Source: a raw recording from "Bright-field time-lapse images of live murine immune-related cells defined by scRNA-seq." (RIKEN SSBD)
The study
Single live mouse cells were filmed without labels, then isolated by an automated cell picker and profiled by single-cell RNA sequencing, which gave each cell its type. One set covers three cell lines (T cell, leukemia, hematopoietic progenitor), the other primary blood mononuclear cells.

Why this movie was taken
It is one recording of many, made to pair the bright-field images of a cell with its sequencing-defined type; it was not chosen for any event and may be uneventful. This cell was typed as the leukemia line; the lines were apparently imaged as a mixture (inferred from the file name). Greyscale transmitted light, 20x objective, one focal plane; brightness is optical contrast and depends on focus, not a reporter. 30 frames, 1 min apart, 0 to 29 min. The field is a 32 x 32 µm crop, enlarged 4x to 0.08 µm per pixel, with fixed contrast and no averaging. The crop appears to be re-centred on the cell, so travel across the dish cannot be read. Any other cell in view is of unknown type. No treatment is recorded; medium, temperature and substrate are unknown.

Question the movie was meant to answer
What do the shape, outline and internal texture of this cell look like over half an hour, and do they change?

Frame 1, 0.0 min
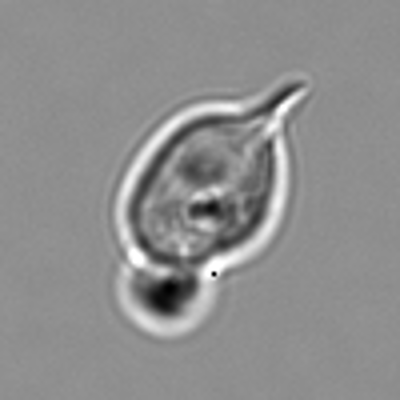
The subject is a single living cell from a mouse leukemia line, a transformed blood cell that in culture usually grows suspended or loosely attached. In such cells generally, a thin actomyosin cortex beneath the plasma membrane pulls the cell toward a sphere; local actin assembly pushes out protrusions, and local weakening of the cortex lets pressure inflate blebs. A large nucleus normally fills much of the interior, with mitochondria and vesicles packed into the remaining cytoplasm. The recording asks how stable this architecture is over half an hour, so that appearance can be paired with the sequencing-defined type.

At the start the cell is intact but not spherical: its body, roughly 10 µm wide and 14 µm long, has a smooth, continuous boundary and tapers into a stiff-looking process about 5 µm long, which suggests polarity or a point of adhesion. At the opposite end sits a rounded, strongly contrasting body about 5 µm wide. It could be a bleb or a contracted rear (uropod), or else a small cell or apoptotic fragment stuck to the surface; one frame cannot decide. The cytoplasm near it is granular. The smoother region toward the process is probably nucleus, its diffuse dark patch perhaps a nucleolus, while the sharper dark structure mid-cell may be a vacuole or dense inclusion.

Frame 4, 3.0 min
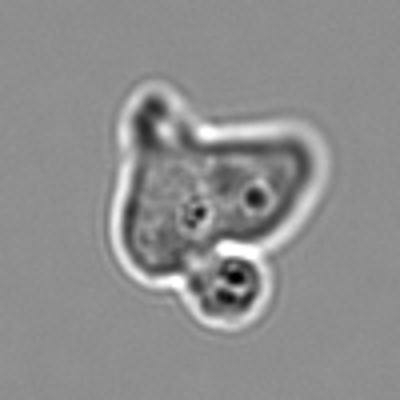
The leukemia cell is actively remodelling its cortex, with large shape changes within single minutes. By 1 min the pointed process is reduced to a short dark flap at the same corner of an elongated, waisted body. By 2 min a thin, pale sheet fans out from that side, and by 3 min a thick, blunt lobe occupies it while a separate knob projects from another corner. The sheet is probably a lamella or ruffle driven by branched actin, and the thicker lobe could reflect myosin contraction pushing cytoplasm forward. The initial process, which I called stiff-looking, may instead have been such a sheet folded or seen edge-on.

The rounded body stays attached throughout, which argues against an ordinary bleb: blebs in general expand for some 10-30 s and retract over 1-2 min (PMC4632591). Its neck looks continuous with the cytoplasm at 2 min and it shows dense granules at 3 min, favouring a uropod, though an adherent fragment remains possible. The mid-cell inclusion persists, and a second dark spot, perhaps a vacuole, is on the flank by 1-2 min; by 3 min what is probably the same one sits, round, within the lobe.

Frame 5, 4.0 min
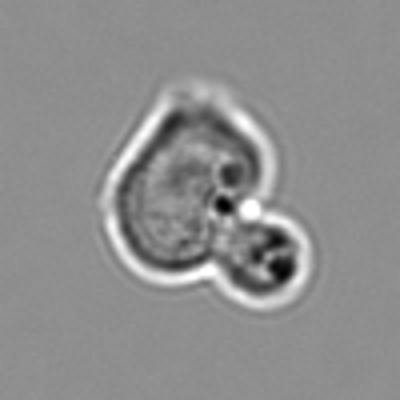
The leukemia cell has withdrawn its blunt lobe within a minute and rounded up, leaving a compact body about 12-13 µm across. Cortical actomyosin tension probably drove this, pushing the lobe's cytoplasm back into the body, although a loosely attached cell could also have tilted and foreshortened the lobe. Protrusion has not stopped: where the knob stood, the body now tapers into a thin, faint fringe, probably a new or flattened actin-rich sheet.

The organelles moved with the cytoplasm. The two inclusions, if they are the same ones, went from about 5 µm apart to about 2.5 µm and now sit beside the neck of the rounded body. A faint contour just inside the opposite margin may be the edge of a large nucleus, which would help crowd them there.

The rounded body now joins the cell through a broader neck with cytoplasm-like texture, and dense granules cluster at its far end. This strengthens the uropod reading, but overlap with an adherent fragment could look similar.

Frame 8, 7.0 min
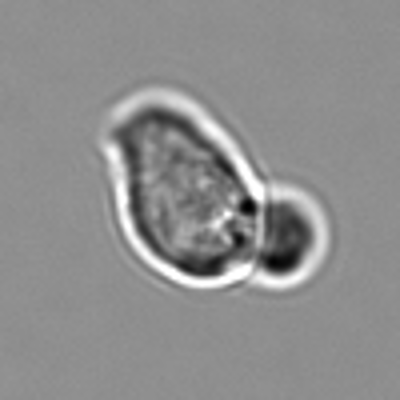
The leukemia cell is cycling between pushing out and pulling in. By 5 min it has stretched to about 19 µm behind a blunt lobe, by 6 min it is a rounded body 10-12 µm across, and by 7 min it is elongated again, its new end opposite the rounded body. Between 5 and 6 min the main body's projected area falls by about a third, so at constant volume it must have become taller. Such swings suggest bursts of protrusion alternating with cortical actomyosin contraction, though tilting of a long cell could contribute to the apparent rounding. At 5 min a curved line crosses the lobe's base. It may be cortex left behind as pressure inflated a bleb, or the front edge of the nucleus; an actin-driven lobe remains possible.

The dense inclusions now lie close to the junction with the rounded body. That body's neck narrows by 6 min, and by 7 min a sharp, continuous line separates the two. The line could be the surface of an adherent fragment or small cell, but it does not decide the matter: in other recordings of this dataset, a similar line crosses the neck of a knob that the cell had itself pushed out, where the thick main body overlaps it. The lost granularity may be a focus change.

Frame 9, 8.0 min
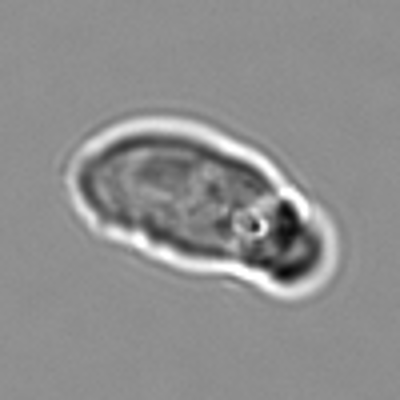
The leukemia cell has taken on a front-to-rear, amoeboid-like shape: a broad, smooth end, a long body and a narrow, granular tail, about 21 µm in all. The body now lines up with the rounded structure instead of meeting it at an angle. Myosin contraction at the narrow end could drive cytoplasm toward the broad one, though passive turning may contribute, and the re-centred crop hides any migration.

The sharp dividing line is gone, and the outline runs over a broad neck into the rounded body, where dense material again gathers. A boundary that vanishes within a minute was more likely the main body's edge overlapping a uropod than a permanent wall, although a fragment tucked against the cell could still mimic continuity.

A ringed inclusion, probably a vacuole or vesicle, sits just ahead of the neck. The smoother forward region may be nucleus; in polarised leukocytes generally, lysosomes and the microtubule-organising centre gather toward the uropod (PMC8184920, PMC3826749). Small scallops along one flank suggest minor ruffles or blebs.

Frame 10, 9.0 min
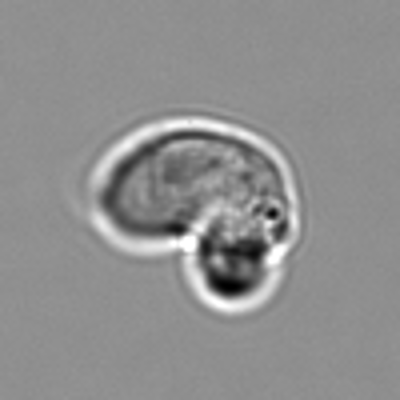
The leukemia cell has bent sharply at its rear, folding the straight 8 min shape into a hook. The granular tail and rounded body have swung through roughly a right angle, leaving a deep cleft on the inner flank and a smooth curve on the outer one. Stronger cortical contraction on the inner flank could do this. So could the main body turning while the rounded body stays anchored, or a loose fragment sliding around the surface.

The rounded body and the cell remain in broad contact, with granular cytoplasm reaching the junction. That still suits a uropod, but a dark band across the junction and notches on both sides would also suit a separate body pressed against the cell.

The dense inclusions, probably vesicles or vacuoles, now lie at the outer side of the bend, still near the neck. The smoother region, with its diffuse dark patch, stays toward the broad end, so the probable nucleus keeps its place ahead of the organelles. The flank scallops have vanished, consistent with short-lived ruffles or blebs.

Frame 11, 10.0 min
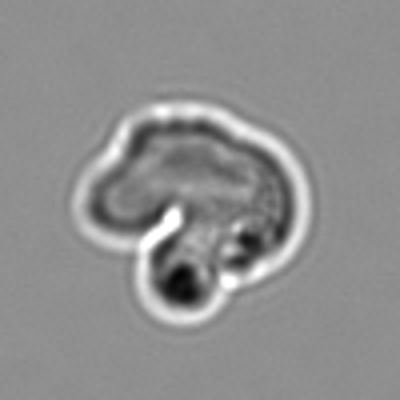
The leukemia cell has curled further, closing the hook's inner cleft into a narrow slit about 4 µm long, with the rounded body now tucked toward the front lobe. Its broad end, smooth a minute ago, is now a blunt lobe set off by a shoulder on the outer flank. Uneven cortical actomyosin tension could do both, tightening at the slit and shoulder while cytoplasm bulges between them. The lobe looks free of granules, as a new bleb or pseudopod often does, but it could also hold part of a deformed nucleus.

The dark band across the rounded body's junction is gone, and pale cytoplasm appears to run from the cell into it, with dense material gathered at its far end. This again favours a uropod, though a sharp outer notch keeps an attached fragment possible. The inclusions remain beside the neck, now as two blurred dark masses, probably because they shifted out of focus rather than changed in content.

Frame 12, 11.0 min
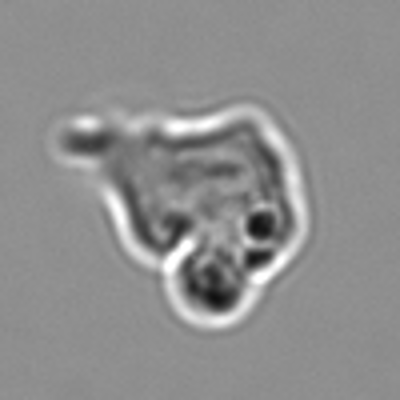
The leukemia cell has exchanged its blunt lobe for a narrow process about 5 µm long, which leaves a compact, angular body behind. The flanks beside the process are straight to slightly concave, as if cortical tension were drawing the surface taut. Actin assembly probably extended the process, but it could also be the lobe's remnant, held by an adhesion while contraction pulled its contents back. Its blurred tip suggests it lies above or below the body's focal plane. It resembles the process at 0 min, so such extensions may recur; a faint fringe beside it may be a thin sheet.

The slit has shortened to about 3 µm but still partly separates the rounded body, whose dense mass now appears as several granules. Mottled cytoplasm meets them across the neck, again suiting a uropod without excluding a fragment. The paired inclusions are sharp again, one round and ringed, the other flattened near the outer notch, which supports the earlier reading that they had blurred through defocus.

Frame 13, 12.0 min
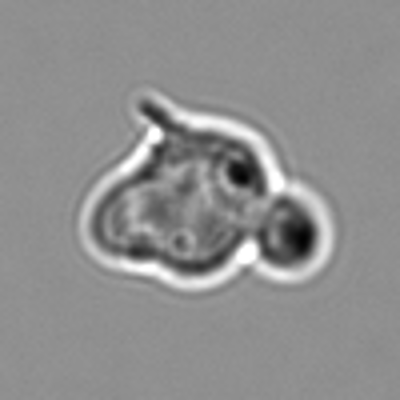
The leukemia cell has uncurled. The slit beside the rounded body has opened into a shallow notch, and the flank between that body and the process has swelled into a broad, smooth lobe. The whole assembly is about 19 µm long, slightly less than a minute ago because the process has shortened while the folded body opened out. Relaxed cortical tension along that flank could let cytoplasm flow outward, although actin-driven protrusion or rolling of the cell could also contribute. The process, if the same one, is now thinner, about 3 µm long and sharply focused. It may be a remnant being withdrawn, or a thin sheet seen edge-on.

The rounded body has lost its several distinct granules and shows one dense mass at its far end, perhaps through tilt or defocus. A pale neck still joins it to the cell, but a dark rim on its near side keeps an attached fragment plausible. The ringed inclusion stays on the flank opposite the notch, while its flattened partner is no longer distinct. A small ringed vesicle, probably newly brought into focus, lies near the opposite flank.

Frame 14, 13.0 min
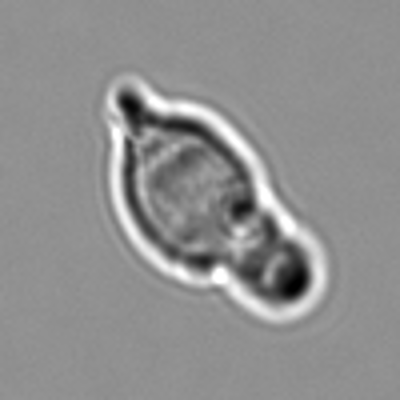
The leukemia cell has pulled in its broad lobe and drawn itself out along a single axis, about 22 µm long, with the process at one end and the rounded body at the other. The main body is now a smooth oval about 10 µm wide, as expected if cortical tension evened out along the flanks and moved the lobe's cytoplasm back inward, though rolling could contribute. The process has become a short, dense knob, suggesting partial withdrawal, or a sheet seen at a new angle.

The rounded body now forms the end of a tail about 6 µm wide. Its outer notch has nearly smoothed out, its near-side rim is gone, and mottled cytoplasm runs through the neck, again favouring a uropod. A pale arc still bounds the dense mass at its tip, so an overlapped fragment remains possible. The dense inclusion has moved to the neck, while an evenly textured region with a faint curved edge, probably the nucleus, fills much of the oval. That restores the nucleus-forward, organelles-rearward layout seen at 8 min.

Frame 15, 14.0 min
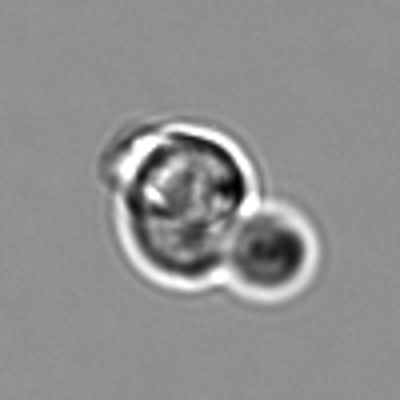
The leukemia cell has rounded up within a minute, trading its drawn-out oval for a compact body about 10-12 µm across. Its projected area falls by about a fifth, so it has become thicker. As at 6 min, a burst of cortical actomyosin tension probably shortened it, although tilting could foreshorten a long cell in the same way. The dense knob is gone, and a faint, thin crescent about 5 µm wide now fringes that side. This supports the idea that the knob was an actin-rich sheet folded or seen edge-on, though a new ruffle could have replaced it.

The rounded body is nearly circular and still about 5 µm across, as it was when it formed the end of the tail, but deep notches now flank it and a pale band runs along the junction. The change is therefore at the neck: rounding of the main body probably pinched it or drew its edge over it. A separate small cell or fragment would look much the same, so the band alone does not overturn the continuity seen at 13 min.

The dense inclusion remains on the flank near the junction. The coarser interior texture probably reflects a thicker cell or shifted focus, and the nuclear edge is no longer clear.

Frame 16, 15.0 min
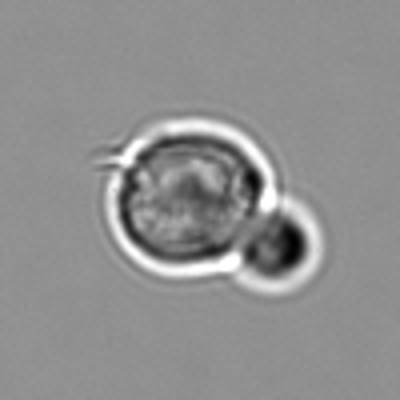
The leukemia cell holds its rounded state for a second minute but has relaxed into a smooth oval about 10-12 µm across, broadening where it was narrow at 14 min. Cortical tension probably remains fairly even around the body, with cytoplasm redistributing inside it, though a small roll would look similar. The crescent has been replaced by a thin spike about 3 µm long at the same side. A sheet turned edge-on or folded would explain this quick swap, though it may instead have retracted to a narrow filament.

The interior is now finer-grained, with a curved contour beneath one flank that is probably the nuclear edge and a diffuse central dark patch that could be nucleolus. The dense inclusion stays near the junction. There, the pale band has given way to cytoplasm-like grey, and the cell's dark rim is interrupted for about 3 µm across the neck. This again suits a connected, uropod-like knob, although overlap could hide a boundary. The rounded body keeps its size of about 5 µm, its dense material again at the far end.

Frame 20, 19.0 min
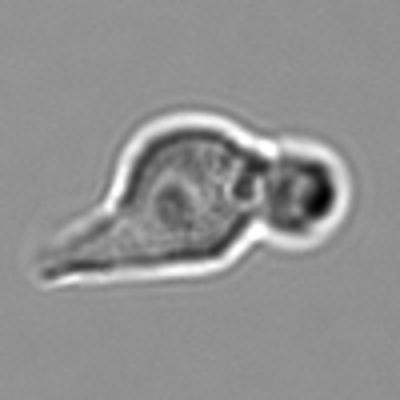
The leukemia cell has launched a sustained burst of protrusion, always from the end opposite the rounded body, so its front-rear axis persists through the shape changes. The 15 min spike gives way to a frayed, faint fringe at 16 min, a pale knobby outgrowth on a narrow neck at 17 min and a smooth blunt lobe at 18 min. By 19 min a straight-edged wedge stretches the assembly to about 25 µm, its longest yet. Actin-rich sheets probably build the front, with contraction pushing cytoplasm into the lobe; the lobe's blur suggests it extends above or below focus.

A diffuse dark patch, probably nucleolus, now lies near the wedge's base, while the dense inclusions stay crowded at the junction.

A thin line crosses that junction at 18 min, as at 7 min, but has faded by 19 min, when grey material again fills the neck. The rounded body stays about 5-5.5 µm wide while the cell deforms. Little cytoplasm can therefore be flowing in or out of it, as expected for a tightly pinched uropod or for a separate small cell; its position at the rear pole fits the first and does not exclude the second.

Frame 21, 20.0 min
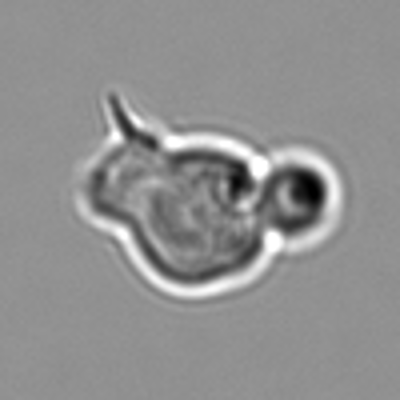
The leukemia cell has pulled its long wedge back within a minute and split its front into two structures: a blunt lobe about 6-7 µm wide and, at its shoulder, a bent spike projecting about 3-4 µm. The assembly shortens from about 25 to 20 µm. Cortical actomyosin contraction probably drew the wedge's contents back, while the spike may be what remains of its actin-rich sheet, folded or seen edge-on; a newly assembled process is also possible.

The bulging flank has switched sides, and the front now bends the other way. Rolling about the long axis could produce this near-mirror change, but the dense inclusion stays on the same flank beside the neck, so local contraction and cytoplasmic flow may contribute. The probable nucleolar patch has lost definition, perhaps by moving out of focus.

The rounded body, still about 5.5 µm wide, now shows a nearly closed rim between deep notches. A separate small cell would look like this, but so would a pinched uropod, so the rim does not tell them apart.

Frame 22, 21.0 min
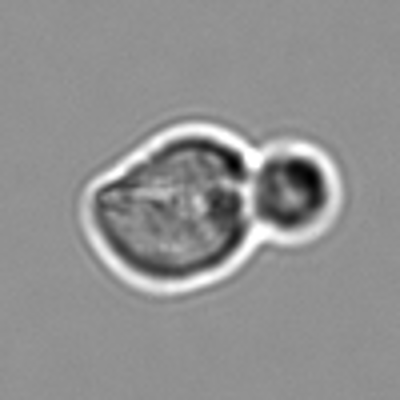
The leukemia cell has absorbed its spike and smoothed its lobe into the body within a minute, leaving a compact teardrop about 11 by 13 µm. Evenly distributed cortical actomyosin tension would erase the indented flank this way, although rolling could hide a protrusion above or below the cell. The rounding is less complete than at 6 or 14 min, since one end stays pointed. Fine streaks now converge on the blunt point where the front was. They may be folds in membrane and cortex left by retraction, or the former spike or sheet lying over the body.

A pale band crosses the whole junction, as at 14 min, and the rounded body is nearly circular at 5-6 µm, with dense material around its far side. The band has now appeared twice as the main body drew in, which suggests that contraction narrows the neck or brings the main body's edge across it; an attached small cell would also keep this outline.

The dense inclusion stays in the corner beside the junction, and a mottled dark patch about 3 µm wide has appeared next to it, probably clustered vesicles moved into focus. The nuclear edge is not clear.

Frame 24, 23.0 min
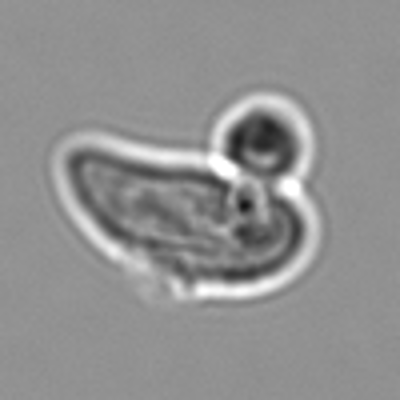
The leukemia cell has resumed protruding, then stretched into an elongated form. At 22 min a blurred, streaked process about 4-5 µm long extends from the blunt point, probably actin-rich membrane. By 23 min a broad, smooth lobe makes the main body about 19-20 µm long and 8 µm wide, while a faint fringe frays from the flank. Cortical contraction probably squeezed cytoplasm lengthwise; the fringe may be the process displaced sideways or a new ruffle.

The rounded body, still 5-6 µm wide, now sits on one flank, with the cell's end bulging past it. This loosens the fixed front-rear axis I proposed at 19 min. A uropod normally forms the rear pole, so a knob left on the flank means either that the cell is repolarising away from it or that it is an attached small cell carried along. The grey neck between them suits continuity, and rolling may contribute.

Beside the junction, the dense inclusion sits in a pale-edged compartment, probably a vacuole, and the mottled vesicle-like patch lies deeper. Organelle crowding there persists despite the reshaping.

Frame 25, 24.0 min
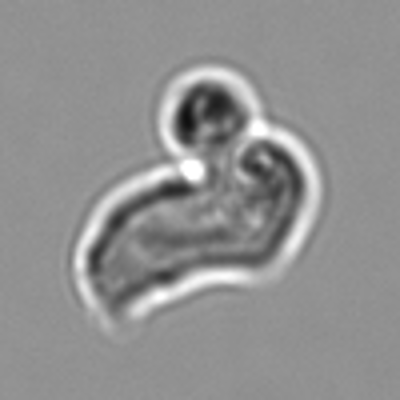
The leukemia cell has bent into a crescent about 19 µm long, its flank opposite the rounded body changing from convex to concave within a minute. Stronger cortical actomyosin contraction on that side could do this, although the cell may also have rolled or pivoted. The frayed fringe is gone from the flank, and the far end now fades into a thin, pale tip. That suggests a membrane sheet relocated or newly formed at the pole.

At the junction, the cell's dark rim is interrupted for about 3-4 µm, and mottled, faintly streaked material runs from its cytoplasm into the rounded body, where several dense granules have reappeared. This is one of the clearest signs of a continuous neck, and so favours a uropod-like knob, although overlap could mimic it.

The dense inclusion, now less sharply defined, lies in the bulge beside the neck, among mottled, probably vesicle-rich cytoplasm. The smoother, elongated region toward the tip may be a nucleus stretched with the cell.

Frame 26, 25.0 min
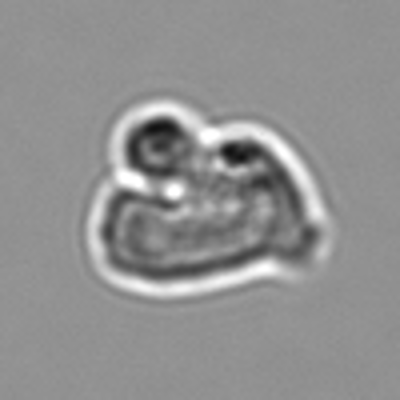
The leukemia cell has reversed its bend, and protrusion now appears at the other end. The crescent's concave flank has become convex, its long arm has folded toward the rounded body around a slit about 5 µm long, and its thin tip has withdrawn into a smooth, blunt end. The opposite bulge now carries a short, blurred process about 3 µm wide, probably newly assembled actin-rich membrane. The dense inclusion stays on that bulge's side of the neck, so a simple flip of the cell is unlikely. Cortical contraction along the slit with relaxation outside could drive the folding, though passive pivoting may contribute.

Mottled cytoplasm still runs into the rounded body without a dividing line, a second minute of apparent continuity that modestly favours a connected neck; overlap remains possible. The inclusion is now compact and dark, probably through refocusing. A long, pale-edged contour in the body may be the nucleus, with vesicle-like spots between it and the neck.

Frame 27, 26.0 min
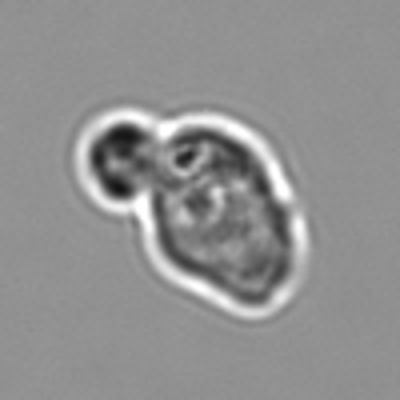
The leukemia cell has unfolded, opening the 5 µm slit into a shallow corner and gathering its bent arm into a broad, tapered body about 15 by 10 µm. Easing of cortical tension along the inner flank would let cytoplasm spread back this way, although pivoting could also swing the arm clear. Through this bending and unbending the line from cell centre to rounded body has turned by roughly 140° since 22 min, so the cell has reoriented and not just flexed. The short process has gone as a distinct structure, leaving a small indentation on that flank beside a smooth bulge; it was probably withdrawn or absorbed, or has moved out of focus.

Mottled grey material still bridges the rounded body and the cell, whose dark rim is interrupted at the junction. This third minute of apparent continuity, now with the slit open, makes a connected neck somewhat more likely; an overlapping fragment is not excluded.

The dense inclusion again sits inside a pale-edged compartment beside the neck, as at 23 min, supporting a vacuole with dark contents. A pale-bordered patch deeper inside may be clustered vesicles. The long nuclear-like contour is no longer clear, probably because the cell thickened or turned.

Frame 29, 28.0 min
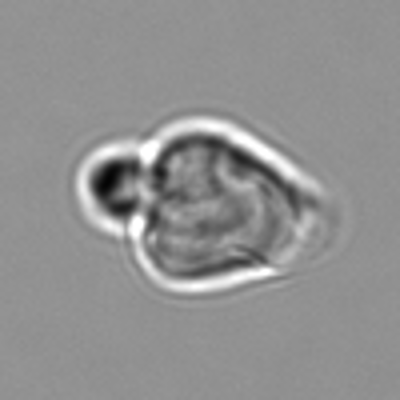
The leukemia cell has rebuilt a leading edge opposite the rounded body, first as a forked point and then as a broad sheet. At 27 min the main body tapers to two dark prongs with a faint fringe beyond them; by 28 min a thin, rounded veil about 6-7 µm wide spans the space between the flanks' ends. This is probably a lamella driven by branched actin, with the prongs being its folded or edge-on margins, although the sheet could also have turned to face us. Its return to this pole partly restores the recurring axis I loosened at 23 min, and the axis itself has turned to a new heading since then.

The rounded body still joins through mottled material at 27 min, but by 28 min, as the main body becomes compact again, a pale band and a darker cell rim cross most of the junction, leaving a gap of about 2 µm. The band's return with compaction, as at 14 and 21 min, fits a neck that narrows or is overlapped when the main body draws in; a small cell held at the rear remains possible.

The vacuole-like inclusion is no longer distinct, perhaps through defocus. Curved contours behind the sheet may mark the nuclear front or membrane folds.

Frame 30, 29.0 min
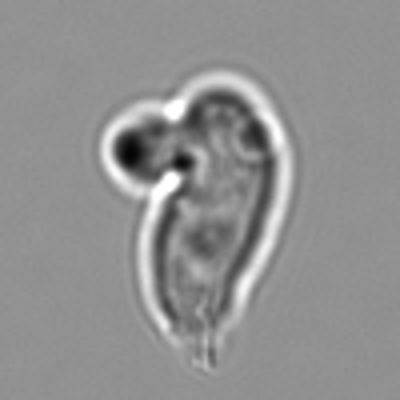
The leukemia cell ends the recording mid-stretch, lengthening from about 14 to 19-20 µm and narrowing to about 8-9 µm within a minute. Cortical actomyosin contraction along the flanks probably squeezed cytoplasm lengthwise. Its projected area also grows by about a fifth, so it has flattened or tilted into the image plane as well, and rolling could contribute. The broad veil is replaced by a frayed, streaked process about 3 µm long at the narrow end, probably the same actin-rich sheet gathered or turned edge-on. The opposite end bulges past the rounded body, which sits on the flank as at 23 min.

The dense inclusion is sharp again beside the neck, supporting defocus at 28 min. A diffuse mid-body patch may be nucleolus.

The band across the junction is gone and mottled material bridges it beside a deep cleft. That boundary has repeatedly come and gone, most clearly when the main body was compact, so a connected, uropod-like knob is the better reading. Its steady 5-6 µm width still leaves an attached small cell possible. Over half an hour, the cell's outline changed continually, while the rounded body and the organelle crowding beside it largely persisted.

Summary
This mouse leukemia cell behaves as a restless, amoeboid-like body. Its actin cortex probably alternates between building thin sheets and contracting, pushing cytoplasm and a deformable nucleus back and forth. It begins with a tapered process (0 min), reduced to a flap by 1 min as a sheet and blunt lobe follow (2-3 min). It rounds up most fully at 6 and 14-15 min, partly at 4, 21 and 28 min, and lengthens at 5, 8, 13, 19 (about 25 µm with the rounded body), 23 and 29 min. It also bends: into a hook at 9-10 min, then a crescent that reverses its curve at 24-25 min, while its axis swings by about 140° from 22 to 26 min. Protrusions form mostly opposite the rounded body, with an exception at 25 min.

That body, steadily about 5-6 µm wide, stays attached throughout, and is more likely a uropod-like rear knob than a separate small cell. A dense, vacuole-like inclusion begins mid-cell and from about 4 min usually lies near its junction. Myosin contraction, actin-driven sheets and nuclear position are inferred, since nothing is labelled; rolling or tilting could contribute to any of the shape changes.

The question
The movie answers the question clearly for outline and partly for texture. The outline changes continually, often within a minute: tapered at 0 min, hooked at 9, nearly round at 14, stretched at 23 and 29. The main body's projected area varies by about a third. Lobes, spikes and thin fringes come and go, but the rounded body remains.

The interior usually keeps a granular region with one or two dense inclusions beside the junction, and a smoother region that is probably nucleus (9, 23 and 29 min). Its apparent texture varies, coarse at 14 min and finer at 9 and 29, but one focal plane cannot separate organelle rearrangement from changes in thickness or focus. Whether this is typical is open: of three other cells typed as this line, two also push out sheets and carry a narrowed tail or knob, while one stays a quiet sphere for 29 min.

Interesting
1. The rounded body persists for 29 min, longer than a typical bleb, whose retraction takes 1-2 min (PMC4632591). Its apparent boundary comes and goes, most clearly present when the main body is compact. In another leukemia cell and a progenitor cell of this dataset, knobs that grew out of the cell look equally cut off in some frames, so a connected knob is favoured, with moderate confidence. Its near-constant width (5.4 ± 0.3 µm) keeps an attached small cell or fragment possible. An attached cell could add its RNA to the sequenced sample. Membrane dye, DNA stain and confocal z-stacks would test continuity; doublet analysis would help detect a second transcriptome.

2. The dense, pale-edged inclusion returns to the junction despite large deformations. In migrating leukocytes lysosomes gather in the uropod (PMC8184920), so it may be a lysosome or vacuole held at the rear, or simply excluded by the nucleus. Confidence is moderate for position, low for identity. LysoTracker with centrosome and nuclear labels would test this.

3. Rounding and stretching recur irregularly, with thin protrusions favouring one pole even as the axis turns. This could reflect contractility pulses with lasting polarity, or rolling. Confidence is high for shape change, low for mechanism. Faster 3D imaging of F-actin and myosin, with Arp2/3 or ROCK inhibition, would help separate these.

